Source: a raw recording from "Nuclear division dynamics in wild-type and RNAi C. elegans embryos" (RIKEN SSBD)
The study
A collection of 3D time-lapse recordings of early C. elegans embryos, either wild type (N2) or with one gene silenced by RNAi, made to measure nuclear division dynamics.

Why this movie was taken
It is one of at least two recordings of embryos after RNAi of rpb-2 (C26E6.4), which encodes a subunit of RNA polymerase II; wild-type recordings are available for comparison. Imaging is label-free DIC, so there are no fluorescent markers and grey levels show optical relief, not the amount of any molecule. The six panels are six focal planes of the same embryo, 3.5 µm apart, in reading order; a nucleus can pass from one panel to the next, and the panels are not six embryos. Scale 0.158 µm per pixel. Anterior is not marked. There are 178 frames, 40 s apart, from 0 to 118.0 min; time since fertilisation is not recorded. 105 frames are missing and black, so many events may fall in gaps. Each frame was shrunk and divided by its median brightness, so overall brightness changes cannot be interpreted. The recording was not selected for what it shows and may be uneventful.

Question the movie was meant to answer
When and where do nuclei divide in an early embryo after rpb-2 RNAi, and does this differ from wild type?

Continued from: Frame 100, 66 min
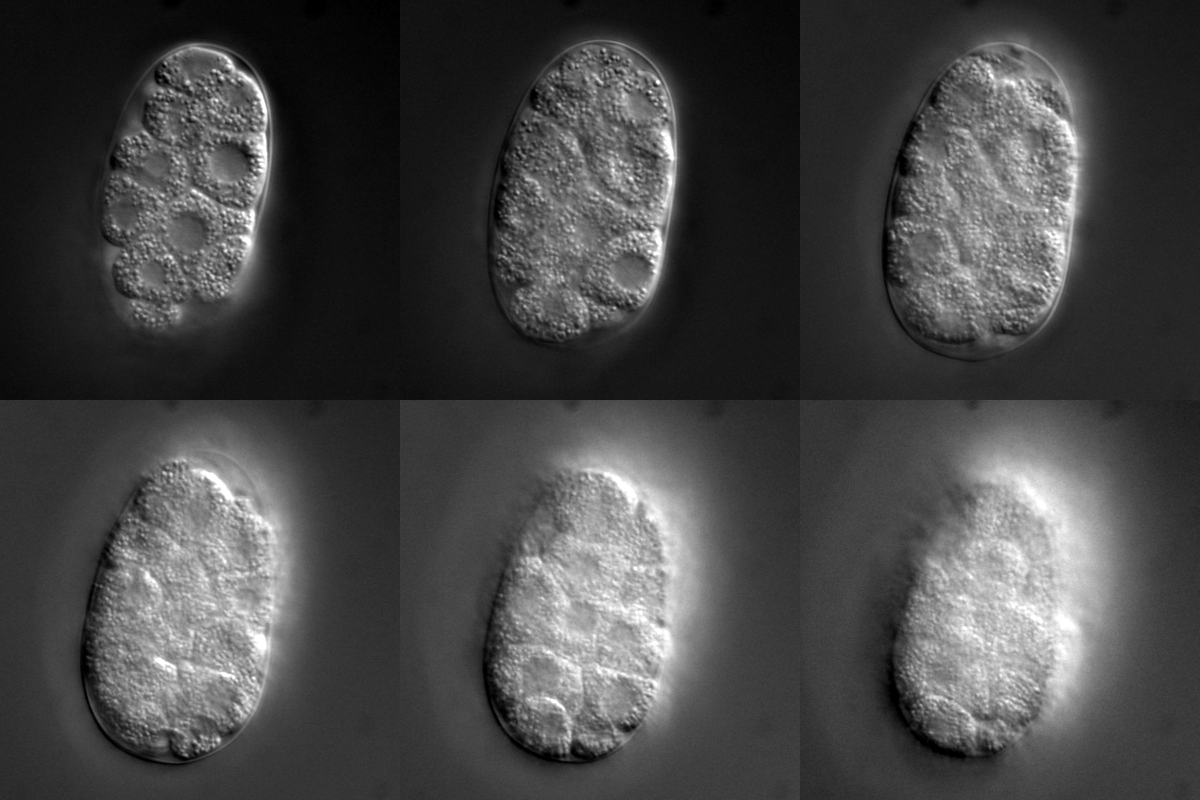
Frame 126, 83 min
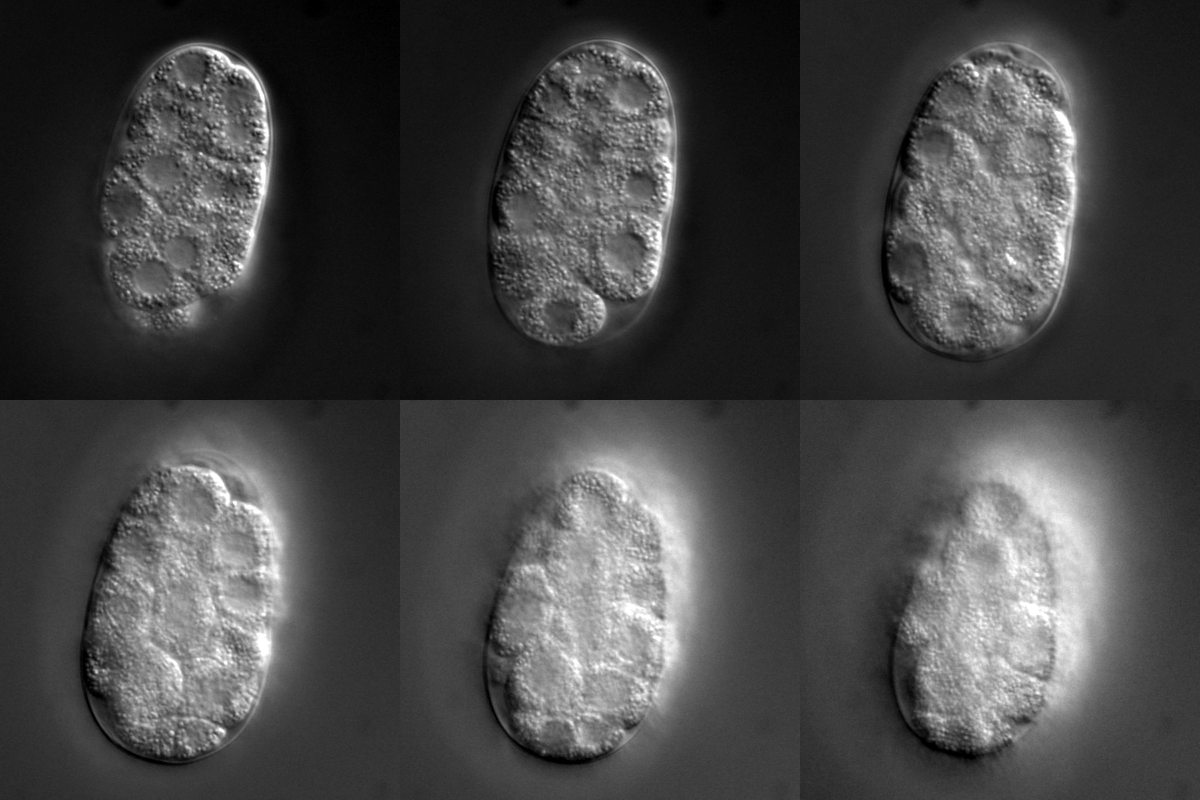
The MS daughters have divided while the candidate E daughter still waits. The large MSa and MSp nuclei lost their round outlines between 73 and 75 min, leaving broad, elongated clear zones; by 77 min small nuclei had re-formed there between new walls. That is about 21 min after MS itself entered mitosis, against 20 min in a wild-type recording of the same series, so *rpb-2* RNAi has not changed the MS cycle.

The posterior ventral cell, probably Ea, shows a single round nucleus at 66-68, 73-79 and 83 min and has not divided. A second undivided nucleus persists deeper, at the same posterior ventral level, and is probably Ep. Both therefore outlast MSa and MSp, as E daughters should. P3 has probably divided too, leaving two cells at the posterior tip.

The probable Ea still touches the ventral eggshell, its nucleus 5-8 µm below the surface. In the wild-type recording Ea's nucleus had sunk to nearly 10 µm by 80-83 min, with a neighbour's nucleus between it and the eggshell. Ingression relies on embryonic transcription [PMC10081768], so this suggests delayed gastrulation, though the lineage is unmarked.

AB cells mostly keep visible nuclei; rounding at the anterior suggests approaching mitosis. A deep posterior-dorsal cell, probably a C daughter, has a swollen nucleus.

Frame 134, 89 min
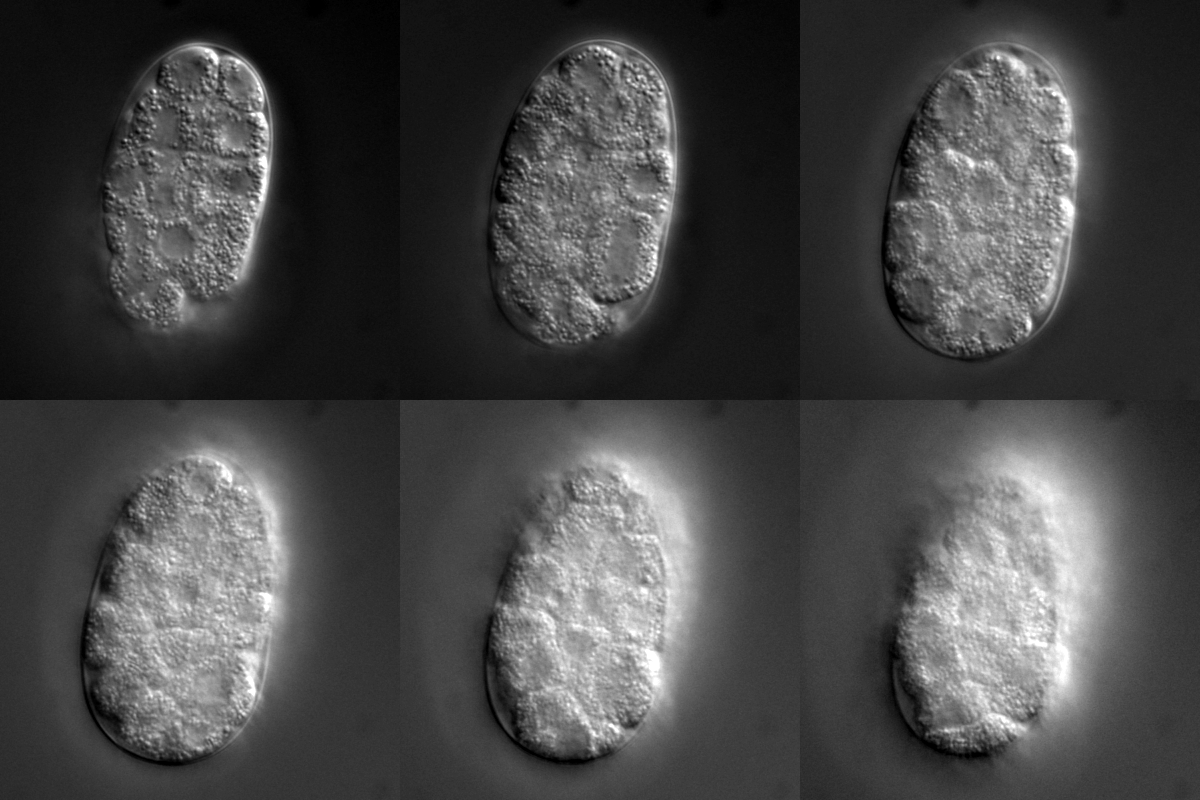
The probable Ea has now entered mitosis early and while still against the ventral eggshell, a clear sign of an *rpb-2* RNAi effect if its identity is right. Its nucleus kept swelling, round and sharp, through 87 min; by 89 min it is an elongated, lengthwise clear zone, so the envelope has broken down and a spindle has probably formed. The second, deeper E nucleus is losing its round outline too.

E itself lost its nucleus between 53 and 55 min, so its daughter's cycle lasted about 34 min. In a wild-type recording of the same series Ea took 41-42 min, close to the published 42 min, and entered mitosis about 23 min after the MS daughters; here the gap is about 14 min. Embryos without zygotic WEE-1.1, a mitotic inhibitor, show a 32-min cycle and a 10-min gap [PMC4152275], so reduced transcription of such a brake would explain the early entry.

Ingression has also not happened: the nucleus lies about 8 µm below the surface, where wild-type Ea was at about 11 µm by now and still sinking.

AB cells are dividing again, patchily: several round nuclei vanished between 85 and 89 min, and a cleft splits the anterior tip. The swollen, probable C-daughter nucleus disappeared by 85 min; a wall had appeared by 87 min and a smooth nucleus by 89 min, suggesting division. Maternal supplies evidently still support mitosis.

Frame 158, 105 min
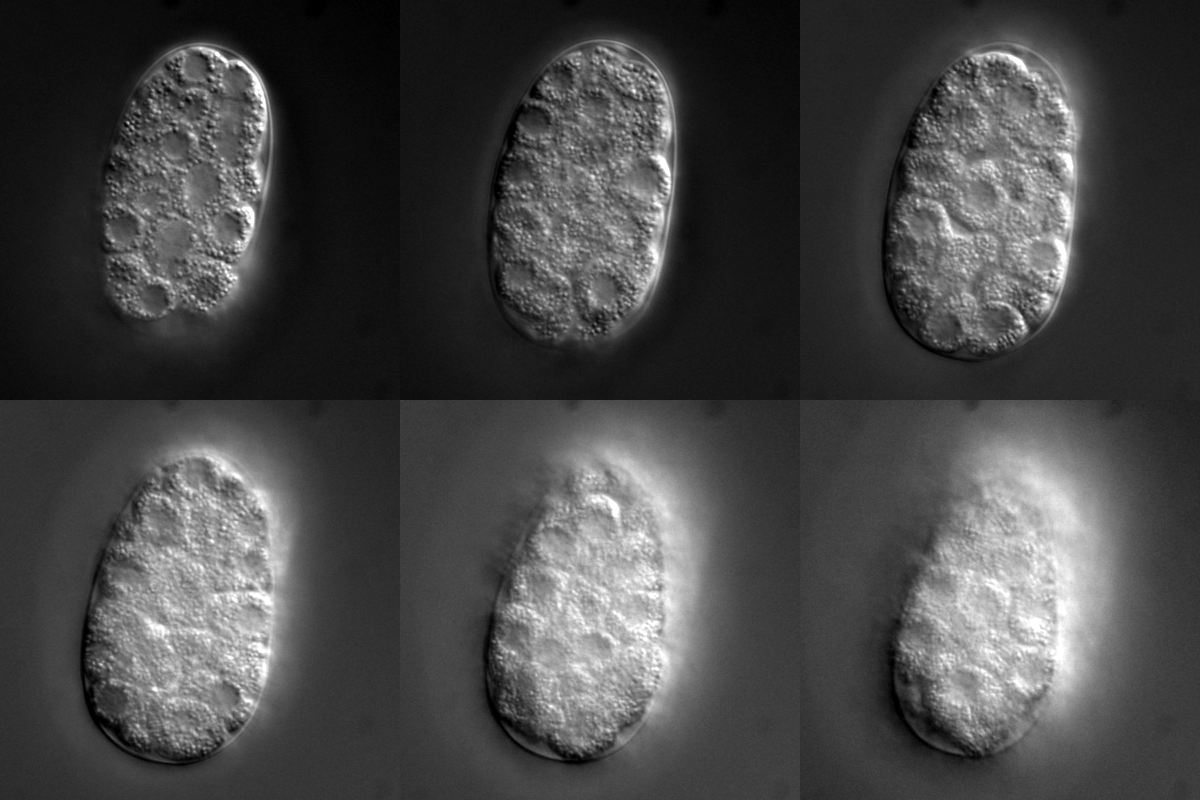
The probable Ea has finished dividing at the ventral surface, so it never ingressed. At 90 min its single spindle zone has given way to separate posterior and anterior territories with a rounded ventral lobe, and by 93 min two nuclei lie about 12 µm apart along the embryo's length. They remain there through 105 min, swelling into round discs only 4-8 µm below the surface. The deeper E nucleus, probably Ep's, became a faint elongated zone at 90 min, so Ep apparently followed within about two minutes.

The lengthwise division contrasts with wild-type Ea and Ep, which normally divide left-right after ingressing. In a wild-type recording of the same series Ea's nucleus was still undivided at 96 min and had sunk to 13-15 µm. Division of Ea or Ep before they are covered is the usual definition of a gastrulation defect [PMC10081768], and depleting the largest RNA polymerase II subunit by RNAi blocks germline-precursor ingression in most embryos [PMC4991786]. The embryo therefore behaves as expected if zygotic transcription is reduced, although its lineage is unmarked.

Many other cells are in interphase, with swelling round nuclei at several depths. Two nuclei sit side by side at the posterior pole, perhaps in P3 or C descendants. Two central shallow nuclei have become broad and ragged-edged by 105 min, suggesting approaching mitosis. Maternal supplies still appear to sustain cell cycles.

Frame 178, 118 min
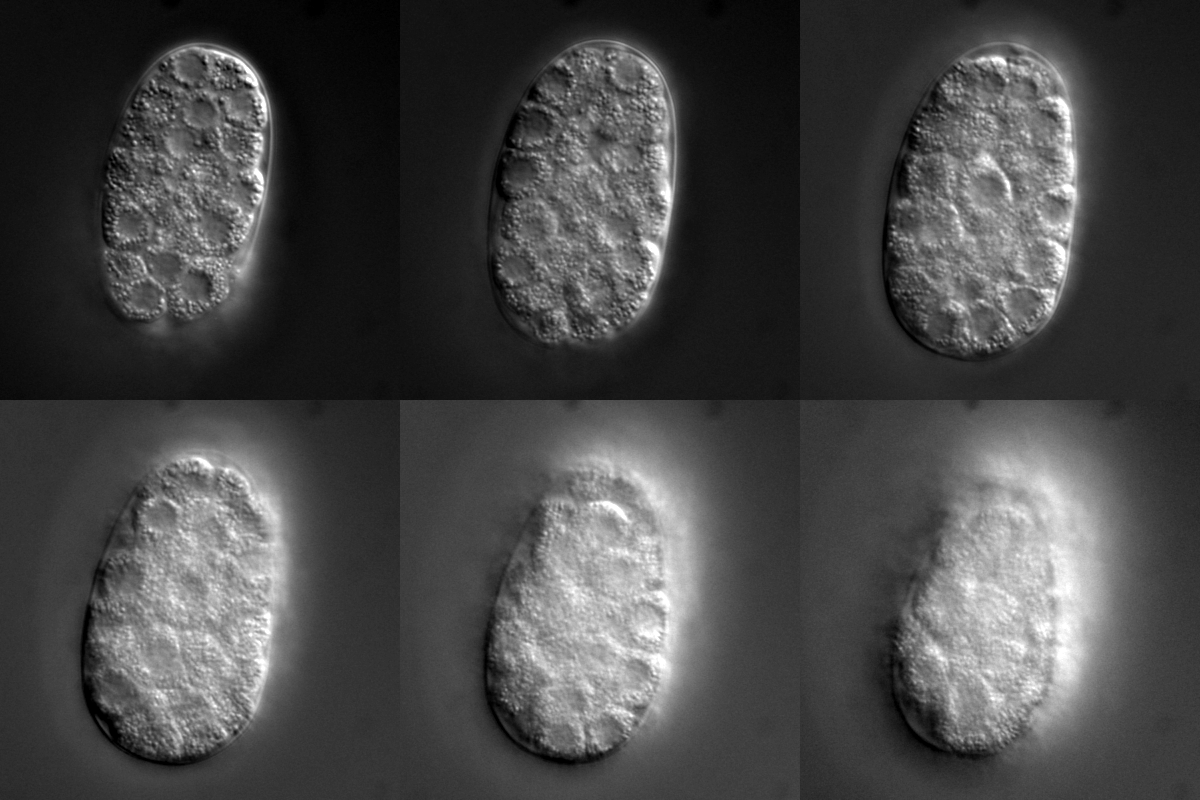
The embryo passes through another patchy round of division and returns to interphase, so its cell cycles are still running when the recording ends. The two broad, ragged shallow nuclei at 105 min had gone by 107 min as a new wall crossed the posterior region, supporting the earlier guess of mitosis. By 109 min small nuclei lay in the posterior shallow region, and they had swollen into round discs by 118 min. A deep side-by-side pair had also vanished by 109 min, so those cells probably divided too.

Other cells wait: the central interior cell keeps one nucleus, as do the paired cells at the posterior pole. Lineages therefore still differ in timing, probably through inherited maternal factors.

The probable E descendants make no clear move inward. The anterior Ea daughter's nucleus can be followed to 118 min and stays about 7-9 µm below the ventral surface; the posterior one grows indistinct in its plane after 107 min and cannot be traced further. Wild-type Ea was already 13 µm deep more than 20 min earlier.

In other work, RNAi of another RNA polymerase II subunit makes most embryos fail gastrulation, with the germline precursor left at the surface [PMC4991786]. This embryo fits that pattern, but a general division arrest is not reached by the end of the recording.

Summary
Maternal RNA and protein appear to drive the early divisions of this embryo, while inherited polarity makes each lineage divide at its own time and size. The pronuclei met at 0 min, and the zygote split into a larger AB and smaller P1 by 8 min. AB was in anaphase at 19 min while P1 lagged, and four cells were present at 23 min. At 29 min they were in interphase and rearranging. ABa and ABp divided first (33-37 min), then EMS (by 39 min), and P2 split unequally into C and P3 by 41 min.

AB cells divided again near 48 min, MS and then E by about 55 min, and C probably by 59 min. Another AB round ended near 66 min, and MSa and MSp divided at 75-77 min. The probable Ea entered mitosis at 89 min, still at the ventral surface, and its two daughters were visible lengthwise by 93 min; Ep apparently followed at about 90 min. Later rounds became patchy. At 118 min many smaller cells held interphase nuclei, and the one Ea daughter that could be followed had not moved inward.

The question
The movie answers this largely. Early division order, geometry and asymmetry look wild-type: the frames at 8, 19-23, 33-41 and 53-59 min show AB before P1, AB daughters before EMS and P2, and MS before E. AB rounds were about 14 and then 17 min apart. The MS daughters' cycle, about 21 min, matched 20 min in a wild-type recording of the same series.

The difference comes in E's daughters. The probable Ea cycle lasted about 34 min, against 41-42 min in that wild-type recording and 42 min published [PMC4152275]. It trailed the MS daughters by about 14 min instead of about 23. A second *rpb-2* RNAi embryo showed the same effect more strongly: its probable Ea divided about 27 min after E, also at the ventral surface. Wild-type Ea sank from about 7 to 13 µm between 68 and 90 min before dividing, whereas here its nucleus stayed 5-8 µm deep until it divided. Premature division and failed ingression therefore fit reduced zygotic transcription. The limits are unmarked lineages, 105 missing frames, and one wild-type and two RNAi embryos compared in detail.

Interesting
1. The probable Ea cycle was shortened but still exceeded the MS cycle (about 34 against 21 min), and less so in the second RNAi embryo (27 min). The delay may be graded with transcription, for example through residual *wee-1.1* expression, or have a maternal part. Confidence is moderate for the shortening, low for the cause. Histone-labelled lineage tracing, with RPB-2 levels and *wee-1.1* transcripts measured in each embryo, would test it.

2. P2 slid toward ABp at 29 min, shrinking its EMS contact before regaining it by 33 min. Signalling may tolerate a brief loss of contact, since EMS then divided lengthwise and MS preceded E. I am fairly confident of the movement, but not of its meaning; it may be normal or partly rolling. Membrane markers with a Wnt-response reporter such as POP-1, in RNAi and wild type, would test it.

3. AB divisions were nearly synchronous at 46-48 and 63-66 min but patchy by 85-89 min. Unequal cell size or maternal cell-cycle factors could spread timing without new transcription, and wild-type AB sublineages also drift apart, so this need not be an RNAi effect. Confidence is moderate for the pattern, low for the cause. Tracking every AB nucleus alongside cell volume, with stronger RNA polymerase II depletion, would test it.

